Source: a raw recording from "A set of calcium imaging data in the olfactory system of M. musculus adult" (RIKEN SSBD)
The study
The authors use in vivo two-photon GCaMP imaging at several stages of the olfactory system (sensory neuron cell bodies, their axon terminals in glomeruli, and mitral/tufted cells) to compare activity during nasal airflow and during odors.

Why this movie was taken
It is one trial of a series pairing two odors (valeraldehyde, benzaldehyde) with periodic or continuous nasal airflow. Here: valeraldehyde 1:100 with periodic airflow, one artificial sniff per 0.6 s; other trials share this label. Odor, airflow and cell type (mitral/tufted dendrites in glomeruli) are inferred; the GCaMP variant is not recorded. Both panels show the same 509 x 24 µm strip, 0.66 µm per pixel. Top: fluorescence in gray, fixed contrast, lightly smoothed. Bottom: dF/F against the mean of 47-52 s, 4 µm blur: black no change, red +30%, yellow +80%, white +150% or more, blue -25%, cyan -50%. The 207 frames, 0.106 s apart, each average 3 scans and cover 47.0-68.8 s of a 76 s recording. Stimulus times are not recorded; odor onset near 54 s is inferred from other sampled trials, offset unknown. Motion and bleaching are uncorrected and detector offset is not subtracted. No structure is labelled.

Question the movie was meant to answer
Does calcium signal in the strip change with artificial sniffs or around the inferred odor time, and if so where, when and in which direction?

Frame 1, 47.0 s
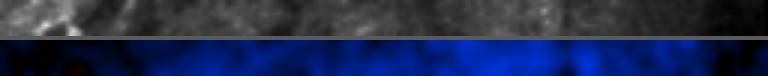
Mitral and tufted cells are the output neurons of the olfactory bulb, and this strip probably crosses the tufts of their apical dendrites inside several neighbouring glomeruli. From other work, each glomerulus collects axons from sensory neurons expressing one odorant receptor. Those axons release glutamate onto the tufts, while periglomerular and short-axon cells limit and spread the drive. Depolarization and spikes admit calcium, which GCaMP reports with a lag of about a tenth of a second for a fast variant (PMC7378796). Because some sensory neurons also respond to airflow pressure, a sniff can drive glomeruli without odor. The trial asks how valeraldehyde changes a system already paced every 0.6 s.

No odor is expected yet. The resting fluorescence shows mottled neuropil with a few brighter processes at one end, probably dendrites or cell bodies, and dark gaps that may be vessels or borders between glomeruli. Calcium signal across most of the neuropil sits below its own 47-52 s mean, most deeply, nearly a fifth, in a broad middle-to-far stretch, and hardly at all among the bright processes. Since that mean includes sniff-driven activity, the dendrites may be in a trough between sniffs. A single frame cannot separate this from slow drift or a focus shift; a rise and fall every 0.6 s would.

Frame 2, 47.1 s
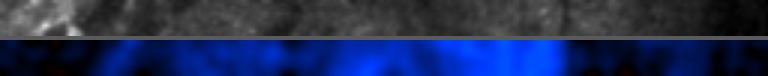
Neighbouring stretches of neuropil are no longer changing together. Calcium signal in the broad middle-to-far stretch sinks a little further below its mean, to somewhat more than a quarter, while the tissue just beyond it climbs back almost to its mean within a tenth of a second. The boundary between them is sharp and lies along a thin dark gap in the resting fluorescence, so it may be the border between two glomeruli. In that case the dendritic tufts on the far side could be starting a sniff-driven calcium rise while those on the near side are still clearing calcium from the previous one. From other work, glomeruli differ in airflow sensitivity and latency because each receives a different receptor type.

Opposite changes argue against a uniform brightness drift. The climb extends tens of micrometres past the gap, while the structures around it move by no more than a few tenths of a micrometre, so a sideways tissue shift is unlikely too. This is one step, so whether it is sniff-locked depends on its recurring about 0.6 s later.

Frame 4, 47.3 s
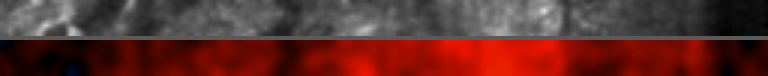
The dendritic tufts are now in a strong, fast calcium rise, probably driven by one artificial sniff, since odor is not expected yet. In the broad middle-to-far stretch, calcium signal climbs within about 0.2 s from more than a quarter below its mean to roughly a third above it. Sensory axons responding to airflow probably release glutamate together, and the depolarized mitral and tufted dendrites admit calcium faster than they can clear it.

The tissue beyond the dark gap rose first but less: it was already above its mean while the middle stretch was only recovering, and was then overtaken. This supports separate glomeruli with different latency and gain, although a lead of one frame is a coarse measure. The bright processes at the near end hardly change and resting structures stay in place, which makes a tissue shift or a uniform brightness change unlikely. Recurrence is still needed to tie the rise to sniffing.

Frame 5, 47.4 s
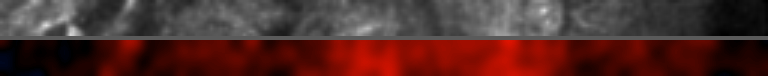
The sniff-like calcium rise has stopped growing, and most dendritic tufts are starting to recover, with pumps and exchangers probably removing calcium as sensory input wanes. Signal in the middle-to-far stretch falls from just under a third above its mean to roughly a fifth, but most of the neuropil is still well above the pre-rise trough.

The decline is uneven. Tissue beyond the dark gap, which rose first, loses about 40% of its excess in one frame and the middle-to-far stretch about a quarter, while a mid-strip patch that rose later holds at about 20% above its mean. Early risers thus seem to fall early, as expected if separate glomeruli receive slightly offset or differently long bursts of sensory input; stronger inhibition from periglomerular cells could also cut the response short where it falls first. A narrow process near the near end also holds its level while the neuropil around it falls, and could be a later-responding dendrite. Resting structures stay in place to within a few tenths of a micrometre, so sideways tissue movement is a poor explanation. The next sniff cycle should show whether the order repeats.

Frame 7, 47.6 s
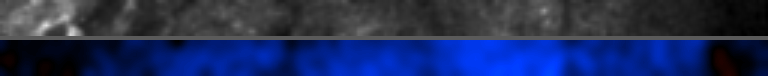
The dendritic tufts have completed one calcium cycle. Most of the neuropil falls from above its mean to a trough within about 0.2 s, and that trough comes roughly 0.6 s after the first one, as expected if each artificial sniff drives a brief burst of sensory input that then stops. The dip is deepest, a quarter or more below the mean, in the same middle-to-far stretch that rose most, and is shallower beyond the dark gap. It need not mean inhibition, because the mean includes the peaks; pumps and exchangers probably just return calcium toward its between-sniff level.

Clearance is not quite simultaneous. A patch in mid-strip and the narrow process near the near end are still around or above their means when most neuropil has dropped below, then follow a frame later, perhaps because their drive lasts longer.

The bright near-end processes barely change, which argues against uniform dimming. One cycle cannot exclude rhythmic tissue movement, especially with so fast a fall.

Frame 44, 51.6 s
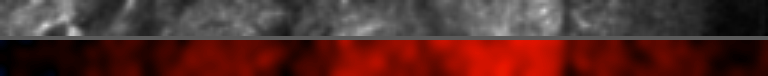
The dendritic tufts are still cycling with the artificial sniffs, and their response has neither visibly adapted nor grown over about four seconds. In the latest cycle the middle-to-far stretch goes from peak to trough to peak in about 0.6 s, swinging from roughly a quarter below its mean to a similar amount above it, much like the first cycle. This recurrence favours sniff-locked sensory drive over slow drift.

The timing differences also repeat. Tissue beyond the dark gap is almost back to its mean while the middle stretch is still low, and over these cycles it leads by about 40 ms, supporting an earlier-responding neighbouring glomerulus. The narrow process near the near end stays high as the neuropil falls and low as it rises, trailing the middle stretch by about 60 ms and the tissue beyond the gap by about 0.1 s. It is probably a dendrite with later input or slower calcium kinetics.

Sideways tissue movement at the sniff rate is only hundredths of a micrometre, too little to make these swings; airflow-locked focus changes remain possible. Without odor, this steady rhythm is the baseline for judging valeraldehyde.

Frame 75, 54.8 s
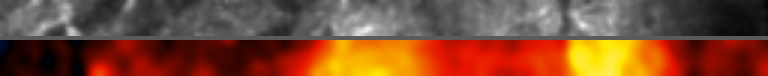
The mitral and tufted dendrites have gained a new calcium response, probably to valeraldehyde, close to the inferred odor onset. The preceding sniff cycle was ordinary. Then, at a phase when the tufts would normally be sinking into their trough, calcium signal jumps within about 0.1 s from near or below its mean to roughly 60-70% above it in a mid-strip patch, and to almost double just beyond the dark gap. The new rise may trail the airflow response because odor must dissolve and activate receptor signalling, whereas pressure acts directly; odor-valve airflow is another possibility.

Sniff sensitivity and this response rank differently: the tissue beyond the gap, weak during sniffs, now leads, while the strongly sniff-driven tissue between the hotspots only reaches about its usual peak so far. This points to different receptor inputs, so the middle-to-far stretch is not one unit. The bright near-end processes barely change and structures hold position through the jump, so movement cannot explain the surge.

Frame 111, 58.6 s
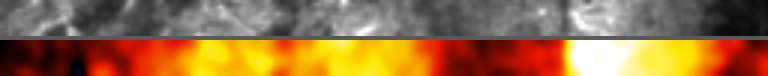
The mitral and tufted dendrites now carry valeraldehyde drive, if the odor timing is right, and over nearly four seconds their response has gone from one large surge to sniff-paced bursts on a raised calcium floor. At 55.0-55.3 s calcium peaked almost everywhere: about 150% or more above its mean just beyond the dark gap, 120% in the mid-strip hotspot, and over 60% in the strongly sniff-driven tissue between them, twice its usual sniff peak. A near-side territory, probably another glomerulus, joined about 0.1 s after the hotspots but reached 140% or more, so its input is later rather than weak.

The territories then adapt differently. The near-side peaks halve within about three sniffs. The hotspot and the tissue between barely pulse at first, then regain sniff pulses as their floor sinks. By 58.6 s the hotspot cycles from about 25% to 75% above its mean, and the tissue between only from about its mean to 20% above. A sensor ceiling is unlikely to hide pulses at 60%, so drive probably outlasted the airflow gaps at first. In other work, glutamate input to these dendrites can be tonic or adapt across inhalations, differently in each glomerulus (PMC8059884); growing inhibition could also contribute.

Beyond the gap, signal still peaks at about 150% or more and falls to around 50% in the trough, each rise taking about two frames and each fall about three.

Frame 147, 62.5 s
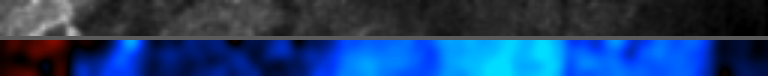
The mitral and tufted dendrites have gone from strong excitation to calcium well below their pre-odor level, probably because valeraldehyde has ended, although the offset is unrecorded. After a last burst near 60.5 s, signal beyond the dark gap falls through its mean by about 61 s and settles about 30% below it with almost no sniff rhythm. The tissue between the hotspots falls furthest, to half or more below its mean, and by 62.3 s pulses only weakly, to about 40% below. The near-side patch still cycles with about half its pre-odor swing and nearly reaches its mean, so the artificial sniffs probably continue and the other territories have lost their response to them.

Adapted sensory axons may release less glutamate, while inhibition from periglomerular and short-axon cells and the dendrites' own potassium currents may hold calcium down. The deepest loss falls where sniffs had driven the largest swings, and losing that drive would by itself lower this tissue most. In other work, calcium suppression in these dendrites nearly always came with reduced glutamate input, with little evidence for lateral inhibition (PMC8059884), so reduced sensory drive is the better-supported cause here, though inhibition is not excluded. The pre-odor troughs were not a true resting floor.

The near-end processes stay about 5% above their mean and the gap stays put, arguing against uniform dimming, though a local focus change remains possible.

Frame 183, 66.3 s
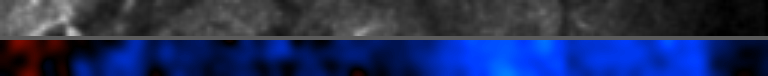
The mitral and tufted dendrites are recovering from the calcium depression, and artificial sniffs again drive them strongly, but glomerular territories recover unequally. Sniff pulses break through first, at about 62.9 s, in the mid-strip hotspot and the tissue between the hotspots, and then grow cycle by cycle. The tissue between, the most depressed, has its pre-odor swing back from about 64.7 s and now goes from about a quarter below its mean to about a third above. The hotspot overshoots its baseline, from near its mean to about 60% above, against 20-25% before the odor. Recovering glutamate release or waning inhibition could restore transmission in both; residual odor or rebound excitability could add to the overshoot.

Tissue beyond the dark gap, the strongest odor responder, lags: clear pulses reappear there only from about 63.5 s, and it still climbs only from a quarter below to about its mean. Its earlier lead over the middle stretch has shrunk. Strength of odor drive alone does not predict lasting depression, because the near-side patch, driven about as strongly at onset, fell least and was cycling around its mean again by about 63 s. Adaptation of each glomerulus's own sensory axons or local inhibition could produce such differences.

Recovery elsewhere argues against bleaching alone, although a residual local focus change beyond the gap remains possible.

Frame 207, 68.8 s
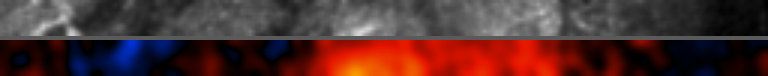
The mitral and tufted dendrites have nearly regained their pre-odor sniff rhythm, but valeraldehyde's after-effects still differ between territories. Over about 0.6 s, the tissue between the hotspots goes from over a third above its mean to a fifth below and back to more than a quarter above. Beyond the dark gap, calcium now peaks slightly above its mean near the gap, so the depression there is lifting too, probably as sensory axons recover from adaptation or local inhibition wanes. That weakens bleaching or a fixed focus change as its cause.

The mid-strip hotspot still overshoots, to about 65-75%, and stays well above its mean when its neighbours have already returned to theirs. Larger, longer glutamate release or residual odor would fit, as would reduced inhibition. The narrow near-end process still lags the neuropil, as it did before the odor, and still cycles mostly below its mean.

The artificial sniffs thus regain control of dendrites that had almost stopped following them after the probable odor response, which reshaped the rhythm glomerulus by glomerulus: excitation, then depression, then unequal recovery.

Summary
Mitral and tufted dendrites in glomeruli receive glutamate from sensory axons, and periglomerular and short-axon cells shape that drive. GCaMP reports the resulting calcium. From 47.0 to about 54.7 s, the dendrites cycle every 0.60 s, probably driven by airflow-sensitive sensory axons. Swings are largest in the middle-to-far stretch, show no adaptation, and begin about 40 ms earlier beyond the dark gap. At about 54.8 s, calcium surges in a mid-strip patch and most strongly beyond the gap, probably from valeraldehyde; a near-side territory follows about 0.1 s later and reaches a similar size. The tissue between the hotspots rises over 60%, then decays toward its mean over about three seconds. At first the mid-strip patch and the tissue between barely pulse; sniff pulses return as their floor sinks. The excitation ends near 60.8 s. By about 61 s, calcium falls below the pre-odor mean, and the sniff rhythm nearly disappears everywhere but the near-side territory. Sniff pulses break through from about 62.9 s in the mid-strip patch and the tissue between, and from about 63.5 s beyond the gap. By 65-69 s, the tissue between has regained its cycle, the mid-strip patch overshoots, and the tissue beyond the gap recovers last. Adaptation and inhibition are plausible mechanisms, but neither is shown.

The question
The movie answers this largely. Dendritic calcium clearly changes at the expected sniff period: the middle-to-far stretch swings about a quarter either side of its mean, from the trough at 47.1 s and the peaks at 47.3 and 51.6 s onward. In a continuous-airflow trial of the same field this rhythm is absent before the odor, which ties it to the periodic airflow. Calcium also changes near the inferred odor time: up from about 54.8 to 60.8 s in glomerulus-sized territories, then down, with unequal recovery by 68.8 s. A second valeraldehyde trial with periodic airflow repeats this sequence, starting about 0.3 s earlier. The direction therefore depends on both place and time. Without recorded stimulus times, neither sniff phase nor odor cause is proven. Sideways movement at the sniff rate is negligible and slow drift is about a micrometre at most, but focus changes and odor-valve airflow are not excluded.

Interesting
1. During the odor, the mid-strip patch and the tissue between switch from sustained calcium to sniff pulses, and the floor beyond the gap sinks from about 75% to 40% above its mean while its peaks fall much less. Sensory axons may adapt, or inhibition may grow and sharpen sniff locking. I am fairly sure of the change but not its cause. Imaging glutamate or axon terminals together with dendrites would separate these.

2. The after-depression is deepest (half or more below the mean) in the tissue with the largest pre-odor sniff swings. Loss of that ongoing drive may explain much of this: with continuous airflow, where there was no such rhythm, the depression was shallower and similar across the mid-strip, between and beyond-gap territories, about a third. In other work, such suppression mostly accompanied reduced glutamate input (PMC8059884), so lateral inhibition is not needed, though not excluded. Confidence is moderate. GABA-receptor block, glutamate imaging and a static reference fluorophore would test this.

3. The mid-strip patch exceeds its pre-odor sniff peaks after about 63.5 s, roughly threefold by 67-69 s. The overshoot recurs in the second valeraldehyde trial and in a benzaldehyde trial with periodic airflow, but not with continuous airflow, so it looks like an enhanced response to sniffs after odor rather than residual odor alone. Disinhibition or facilitated release could explain it. Longer recording after the odor, and air-only trials, would show how long it lasts and whether odor is required.

